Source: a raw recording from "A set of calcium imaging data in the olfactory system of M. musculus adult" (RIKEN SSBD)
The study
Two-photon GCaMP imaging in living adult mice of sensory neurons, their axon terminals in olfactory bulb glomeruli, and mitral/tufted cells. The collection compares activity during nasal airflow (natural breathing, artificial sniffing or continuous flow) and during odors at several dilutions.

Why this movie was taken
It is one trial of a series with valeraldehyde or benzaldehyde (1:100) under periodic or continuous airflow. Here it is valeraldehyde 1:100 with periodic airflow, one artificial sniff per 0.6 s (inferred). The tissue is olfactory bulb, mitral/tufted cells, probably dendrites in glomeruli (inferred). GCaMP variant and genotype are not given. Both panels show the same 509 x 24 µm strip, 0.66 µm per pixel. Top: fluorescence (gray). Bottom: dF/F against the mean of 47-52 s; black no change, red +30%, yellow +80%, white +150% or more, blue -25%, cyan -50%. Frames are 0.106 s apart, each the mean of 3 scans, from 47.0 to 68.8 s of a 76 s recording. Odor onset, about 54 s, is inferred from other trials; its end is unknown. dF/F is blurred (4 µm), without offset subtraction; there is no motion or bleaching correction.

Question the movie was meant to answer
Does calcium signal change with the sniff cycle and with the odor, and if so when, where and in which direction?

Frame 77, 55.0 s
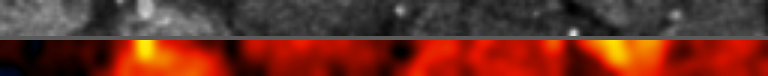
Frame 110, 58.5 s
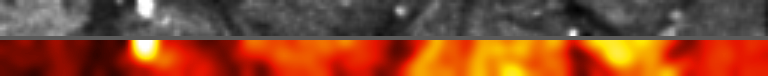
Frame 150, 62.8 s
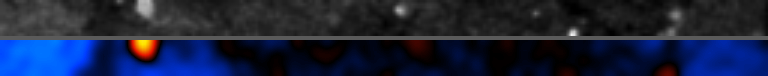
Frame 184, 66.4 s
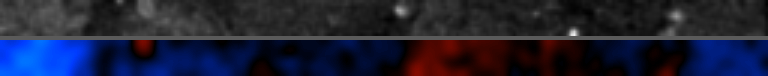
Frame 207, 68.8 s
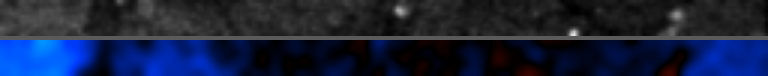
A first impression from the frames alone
A cell body or thick dendrite silent before odor builds up calcium across odor sniffs and stays raised for seconds after its tufts have fallen. Seen: it does not stand out before odor and lights up about one frame after the surrounding tufts. It is near 50% at 55.7 s, and by about 58.1 s even its troughs are near the top of the display range. At 60.7-62.8 s it is still strongly raised while the tufts touching it are below average, and it fades to roughly 0-25% by 66.4 s. Known: external tufted and other juxtaglomerular cells can fire in bursts, and thick compartments clear calcium more slowly than fine tufts. Inference: slow clearance may explain part of this, but build-up followed by several seconds of decay could also be persistent firing, a short cellular trace of the odor. Its size fits a juxtaglomerular soma, but its identity is unknown.

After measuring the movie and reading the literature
Cell near glomerulus stays bright after odor ends
In a mouse's smell center, one cell body brightened over repeated odor pulses and stayed bright for one to several seconds after they stopped in three of six recordings, while the dendrites beside it had already dimmed; slow calcium clearance adding up from pulse to pulse could explain most of this.

Beside a glomerulus lies a compact ovoid about 11 µm wide, cut by the image edge. A bright point inside the glomerulus follows it better than the tuft predicts in the main movie and its repeat, so it is probably a cell body with a process there. Before odor its sniff rhythm is barely more than surrounding blur would give.

Each valeraldehyde pulse excites the tuft, and the soma follows some 70 ms later. After the first two pulses the soma falls quickly; from the third on, its troughs stay high. The display clips later peaks; estimated from edge pixels, peaks rise from 0.96 to about 1.2 while troughs climb from about 0.5 to 0.95. After odor the tuft drops below its baseline, yet the soma is 218% above its own at 61-62 s and 27% at 66-67 s. The repeat trial matches closely, without drift. A tail after build-up appears in 3 of 6 movies; in 124 the same cell declines during odor and leaves little, and two movies are at another focal plane.

Is this an odor trace or slow clearance? Measured over the same short window, the fall after the last pulse is slower than after the first in 3 of 3 movies with a tail (0.31 to 1.8 s, 0.35 to 1.6 s, 0.46 to 1.3 s), but not in 124. One fixed clearance rate is therefore rejected. However, a fixed response with a fast part and a slow part of about 3 s, with no input after odor, reproduces both periodic valeraldehyde trials to within about 5% of the signal, and 124 nearly as well. Slow components adding up over ten pulses are sufficient for most of the finding. GCaMP itself also slows with use (PMC12045362).

What does not fit neatly: 124 alone wants a much smaller slow part, and 120 a faster one. In both periodic trials the decline stalls one to two seconds after odor, when odor-free sniffs go on, and runs above the no-input model; in 120, under continuous airflow, it is even. Sniffs may thus keep adding calcium, but the soma's absolute ripple is no larger than before odor, and odor and airflow differ together.

Persistent juxtaglomerular signals after aldehydes (PMC6397951) and slow interneuron decay (PMC4219419) are in print. The sniff-resolved view of one soma with its tuft below baseline is the remaining addition. Spikes, identity and indicator are unknown; this is one cell in one animal, and the source paper could not be opened.

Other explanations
1. Decay rate that truly changes with use: saturated buffers, sodium/calcium exchange or the sensor, without firing (about 20%). For: tau lengthens pulse by pulse in 120 (0.46, 0.29, 0.21, 0.35, 0.51, 0.63, 0.81, 0.91, 1.0, 1.29 s); GCaMP6f slows about 1.7-fold and jGCaMP8f 3-fold after ten spikes (PMC12045362), close to the about 3-fold in 120. Against: a fixed two-component response does nearly as well in valeraldehyde; 126/127 lengthen more (5-fold).

2. Continued entry after odor, driven by odor-free sniffs (about 15%, can add to the best explanation). For: stall in 2 of 2 periodic valeraldehyde trials, none in the one continuous-airflow tail; soma/ring ripple ratio 2.3 and 1.9 at 61-63.5 s against 1.2-1.3 before odor. Against: odor and airflow change together in that comparison; the absolute soma ripple is not larger than before odor (0.056 vs 0.062; 0.050 vs 0.059); sensor nonlinearity could raise the ratio.

3. Self-sustained firing (under 5%). Against: no plateau, decline starts at the last pulse, hardly any tail in 124.

4. Motion, focus, bleaching, neuropil or lingering odor (under 3% for 126/127). Against: no drift, close repeat, tuft of opposite sign.

Rejected: one fixed exponential clearance rate.

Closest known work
NEAREST: PMC6397951 (opened by keyword passages): mouse juxtaglomerular cells and glomeruli under C3-C7 aldehydes, incl. valeraldehyde, 1:100. Same: varied time courses, some activity persisting after a 2 s odor, simpler transients after a single sniff. Differs: sniff cycles not resolved under multi-cycle stimulation. Left as new: one soma followed sniff by sniff while its tuft goes below baseline.

PMC4219419 (opened): glomerular interneurons decay slowly and variably; tufted cells decay fast and adapt. Differs: sniffs not resolved.

PMC8059884 (opened): glutamate onto mitral/tufted dendrites may facilitate over inhalations or fall slowly after odor. Differs: glomerular glutamate; here the tuft does not stay raised.

PMC13066794 (opened): post-odor glomerular activity anticorrelated with the odor response. Differs: here one soma keeps the same sign.

PMC12045362 (opened): GCaMP decay slows with use.

PMC3578271 (opened): ON, OFF and inhibited juxtaglomerular responses. PMC6597857 (opened): varied durations among sister somata. PMC12044044 (opened): superficial tufted cells evoke mitral depolarizations of about 1.5 s. PMC4689513 (opened): sodium-slowed calcium decay and persistent firing, but in the accessory bulb.

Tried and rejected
My first reading, that decay clearly depends on history, compared a 0.3 s window after pulses with an 8 s tail. With equal windows the lengthening remains (3 of 4 trials, absent in 124), but a fixed fast-plus-slow response largely accounts for it, so that claim is withdrawn.

Equal-window taus after neuropil subtraction (k=0.8) become unstable late in the train (negative or huge values) and were not used.

Level-matched fall rates: only about twofold slower after odor in 126/127 and within scatter in 120.

Height-independence argument from 124's first pulse (est. 1.29): edge-pixel extrapolation differs between edges by up to about 1.5-fold, so only supportive.

Second raised spot (x~666): small tail, only 126/127; not counted. 125 and 123 as negative controls: different focal plane.

